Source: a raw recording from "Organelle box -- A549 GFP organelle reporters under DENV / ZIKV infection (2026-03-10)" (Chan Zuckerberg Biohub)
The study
Live A549 human lung adenocarcinoma cells, each well carrying one GFP-tagged organelle marker, were imaged in 3D every 6 h on a spinning-disk confocal, either uninfected (two wells) or infected with Dengue or Zika virus. The collection records organelles and cell shape over time under these conditions.

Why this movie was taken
It is one of 16 Zika fields with this marker, all from well D2; fields may overlap and are not independent replicates. It was not chosen for its content and may be uneventful. Left panel: GFP-tagged H2BC21, a chromatin marker, as a maximum projection that may not span the full cell depth (gamma 0.7; the brightest parts can saturate). Right panel: label-free phase of the same field, one plane, reconstructed from brightfield. Four frames at 0, 6, 12 and 18 h after the first; 0.353 µm per pixel. Virus was added a few hours before filming; exact time and dose are not given. No channel shows which cells are infected. Cells can move, divide or detach unseen between frames. Bleaching, drift and focus are uncorrected.

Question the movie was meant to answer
In a well given Zika virus, what happens, if anything, to nuclear chromatin, cell shape and cell number over 18 h, and does it differ from uninfected wells?

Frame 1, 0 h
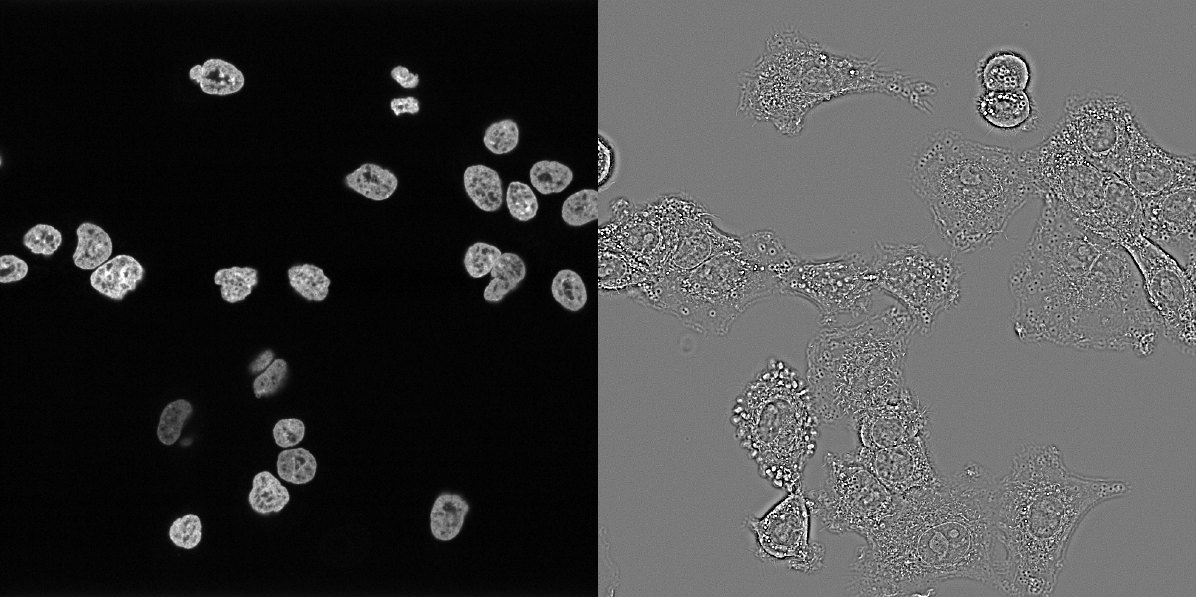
These A549 lung carcinoma cells carry GFP on H2BC21, a core histone built into nucleosomes, so signal density within a nucleus reports how tightly chromatin is packed. Nucleoli and other DNA-poor regions appear as gaps. Brightness between cells also depends on reporter level: one well-spread cell has a clear nucleus in phase but almost no H2BC21 signal. Zika copies its RNA in the cytoplasm on remodelled ER membrane, and although its NS5 protein can enter the nucleus (PMC6953166), effects on chromatin would probably be mostly indirect, through stress, distortion by viral factories, cell-cycle changes or death. The experiment asks whether such effects emerge over 18 h.

Now, a few hours after virus addition, the population looks largely viable. Most of about 26 labelled nuclei are in interphase, with textured chromatin and nucleolar gaps, in cells spread as loose islands. Two spread cells appear to hold two nuclei each. Division continues: two rounded, touching cells hold small, crinkled, dense nuclei, most likely daughters finishing mitosis.

One cell is ringed by blebs or vesicles, suggesting stress without chromatin collapse. Its nucleus is dim and curved, and a small second patch beside it could be a micronucleus or the edge of another nucleus outside the imaged depth. Several nuclei are lobed or indented, and one has an attached bud. Zika builds its replication compartment against the nucleus (PMC13517270), which might indent it, but aneuploid cancer lines also produce such shapes, so these form a baseline.

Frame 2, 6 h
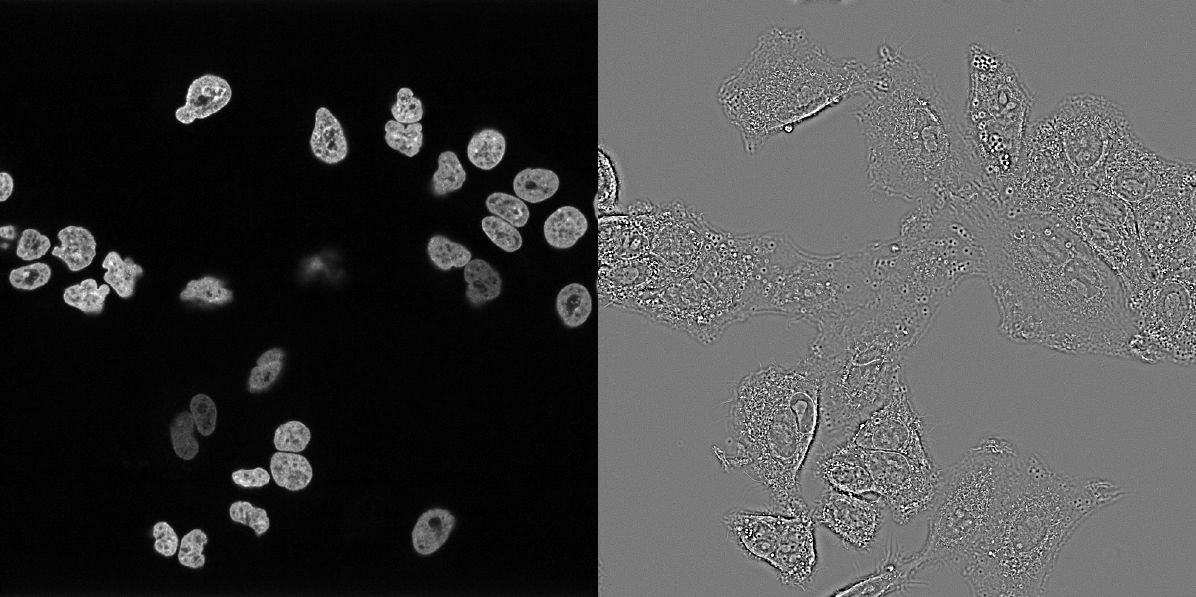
The population is still proliferating and spreading, with no sign of virus-driven killing. Labelled nuclei rise from about 26 to about 33, although migration across the field edge may add some. In the lower island, two single nuclei have each given way to a pair, most likely after unseen divisions. The two post-mitotic daughters have flattened and reattached, their chromatin has decondensed and nucleoli have reopened, so mitotic exit is proceeding. Both nuclei remain lobed and touching, and I cannot tell whether cytokinesis fully separated them.

The blebbing cell now looks less like a stressed one: its ring of blebs is gone and it is well spread, so the blebbing was probably reversible cortical activity. Two full-sized, equally dim nuclei now lie within what looks like one outline. Either the cell divided its nucleus without completing cytokinesis, or it already had two and the second, which may have shown only as a small patch before, has come into the imaged depth. Their matching low H2BC21 level fits sister nuclei from one cell.

One central nucleus has blurred, but its cell remains spread, so it has probably left the imaged depth rather than broken down. Lobed nuclei persist, still without proof of infection.

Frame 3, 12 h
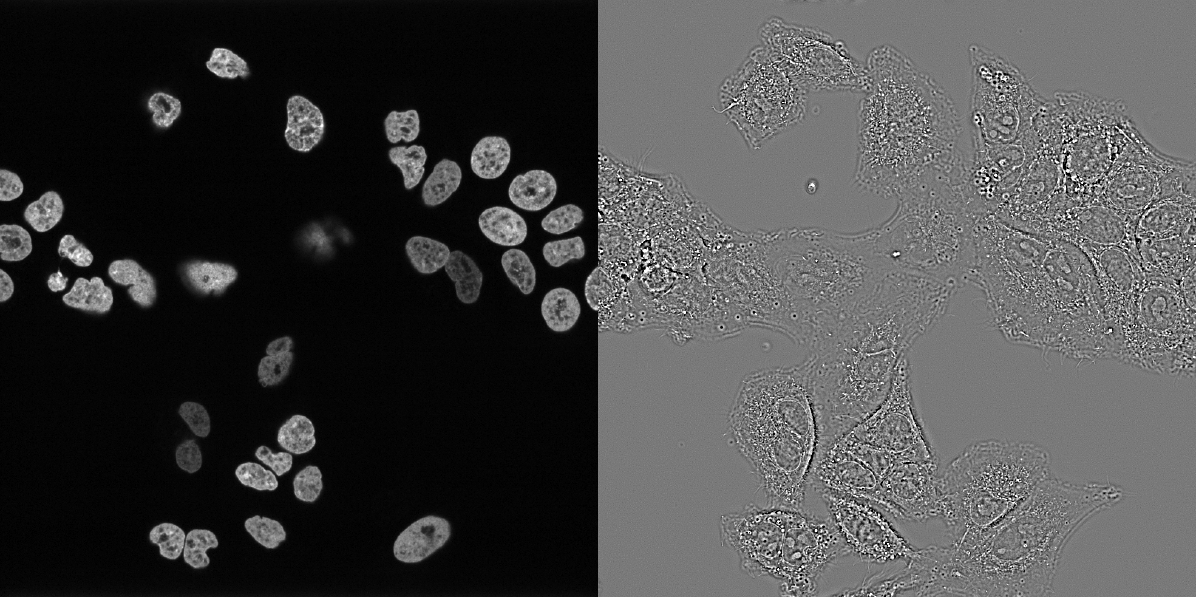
The population keeps dividing, and no Zika-driven loss of cells is visible: labelled nuclei rise from about 33 to about 37, some possibly by entry at the edges. The isolated cell with the budded nucleus has become two adjoining cells, each with a smaller nucleus (about 144 µm² against 257 µm² before), so that abnormality probably did not block mitosis. In the right-hand island, two small nuclei probably replace one, while an earlier close pair has moved apart. The post-mitotic daughter nuclei first seen at 0 h are also separate now.

One exception lies in the left island, where a nucleus of about 210 µm² appears replaced by a smaller lobed one and a compact, bright body, apparently joined by a fine chromatin thread. The thread could be a chromatin bridge after missegregation, common in aneuploid cancer lines, or the nucleus could be starting to fragment. The cytoplasm around the compact body looks shrunken and dark-edged, which makes an early death at least as likely as a faulty division.

A crumpled neighbour has smoothed to two lobes, so lobing is not steadily worsening. The two dim nuclei still share one cell outline, which favours a binucleate cell over completed division.

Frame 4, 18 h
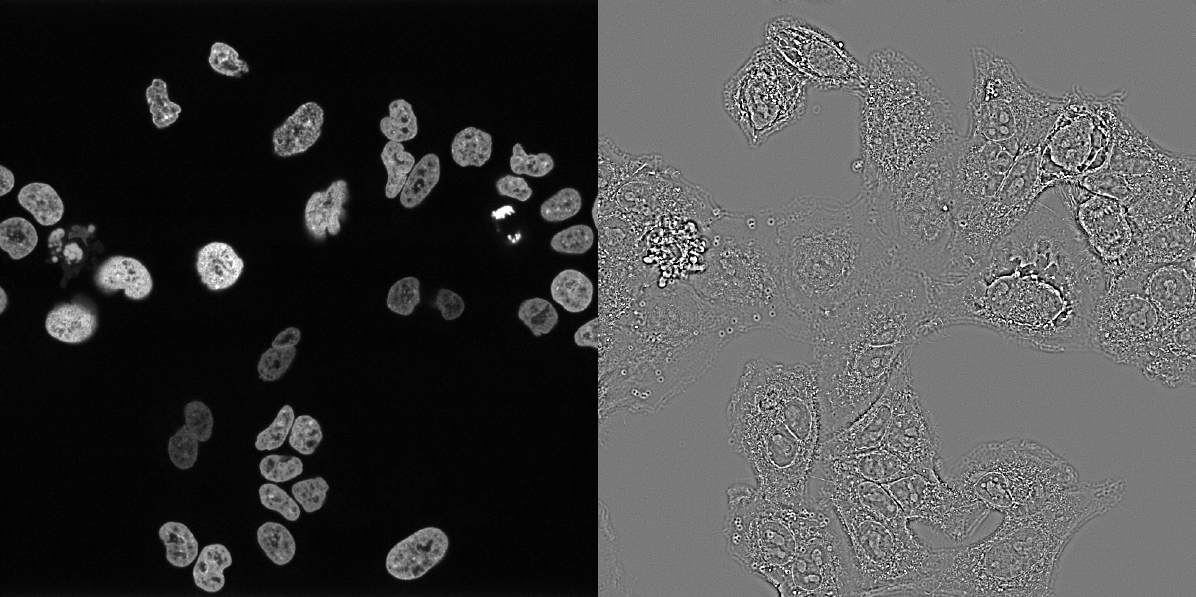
Division and death now occur side by side. In the right-hand island, one cell is in late anaphase: two compact, very bright H2BC21 masses lie about 10 µm apart inside one outline, with only a faint trail of chromatin between them. One mass looks smaller and dimmer, perhaps because it lies partly outside the imaged depth, so equal segregation cannot be judged. A large neighbouring nucleus is probably replaced by two small ones, and the lower island gains one. Nuclei in view rise only slightly, from about 37 to 39.

In the left island, the lobed nucleus and its compact body have given way to scattered fragments in a diffuse haze, and the cell has become a cluster of blebs. This looks like apoptosis; a faulty division could have preceded it.

The right-hand island's large two-nucleus cell has drawn its thick body in around both nuclei, which are smaller and dimmer than at 12 h. That could be stress, a change of shape before division, or nuclei partly leaving the imaged depth.

The blurred central nucleus is back in focus, intact but deeply notched, so it had most likely left the imaged depth. The two dim nuclei touch within one outline, still favouring binucleation.

One death cannot be assigned to Zika without an infection marker.

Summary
H2BC21-GFP is built into nucleosomes, so it tracks chromatin packing through interphase, mitosis and death. Zika replicates in the cytoplasm, so nuclear effects would probably be mostly indirect. At 0 h, about 26 labelled, mostly interphase nuclei show textured chromatin and nucleolar gaps, while two rounded daughters are finishing mitosis; at least one cell carries almost no reporter and escapes the count. By 6 h those daughters have spread and decondensed, and a blebbing cell has recovered, with two dim nuclei in what looks like one outline. Probable unseen divisions raise the count to about 33 by 6 h and 37 by 12 h, with some entry at the edges possible. The cell with the budded nucleus gives way to two adjoining cells by 12 h. Also at 12 h, a compact chromatin body appears beside a small lobed nucleus in the left island. By 18 h that chromatin has fragmented and the cell has become blebs, consistent with apoptosis, while another cell is in late anaphase and a large two-nucleus cell has contracted. The count is about 39.

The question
The movie answers partly. In this field of a Zika-treated well, labelled nuclei rise from about 26 to 39 (all frames), and the cells keep spreading and dividing. Most interphase nuclei keep their chromatin texture and nucleoli, with no population-wide condensation. The clear exceptions are one apoptotic-looking cell (12 and 18 h) and mitotic chromatin (0 and 18 h). Lobed nuclei are present from the start and do not steadily worsen. This movie shows no control, but three fields from the two uninfected wells behave much alike: automated nuclear counts rise about 1.4- to 1.7-fold there, against about 1.5-fold here, with similar nuclear outline, chromatin contrast and increase in cell-covered area. Lobed and crumpled nuclei and a two-nucleus cell also occur without virus. So no Zika effect on chromatin, shape or number stands out, though few fields were compared and nothing shows which cells carry virus. The one death cannot be assigned to Zika. A later effect remains possible: in another study, A549 cells given a high Zika dose began to round at about 24 h and had detached by about 60 h (PMC9431523).

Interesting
1. The blebbing cell has two equally dim nuclei from 6 h, still in one outline at 18 h. A small second patch at 0 h suggests it may already have been binucleate, rather than failing cytokinesis during filming; confidence is moderate that it is binucleate, low on when. Imaging every few minutes with a membrane marker, and comparing binucleation in infected and uninfected wells, would test it.

2. The right-hand island's large spread cell holds two nuclei of unequal H2BC21 brightness from 0 h. Their mean signal falls to roughly 37% and 28% of its start by 18 h, against about 73% for the field's median, and the body draws in around them at the end. Bleaching without new histone in a non-cycling cell, stress, or partial loss from the imaged depth could explain it; confidence is low. An uninfected two-nucleus cell also dims. Full z-stacks, a DNA stain and a cell-cycle marker would separate these.

3. The post-mitotic pair contains conspicuous round vesicles already at 0 h, through 6 and 12 h, and fewer at 18 h. They could be lipid droplets, endosomes or vacuoles. Zika-infected neural progenitors form many vacuoles (PMC7697661), but similar vesicles fill some uninfected cells here, so a link is unsupported. Lipid and lysosome dyes with viral envelope staining, in both conditions, would test it.

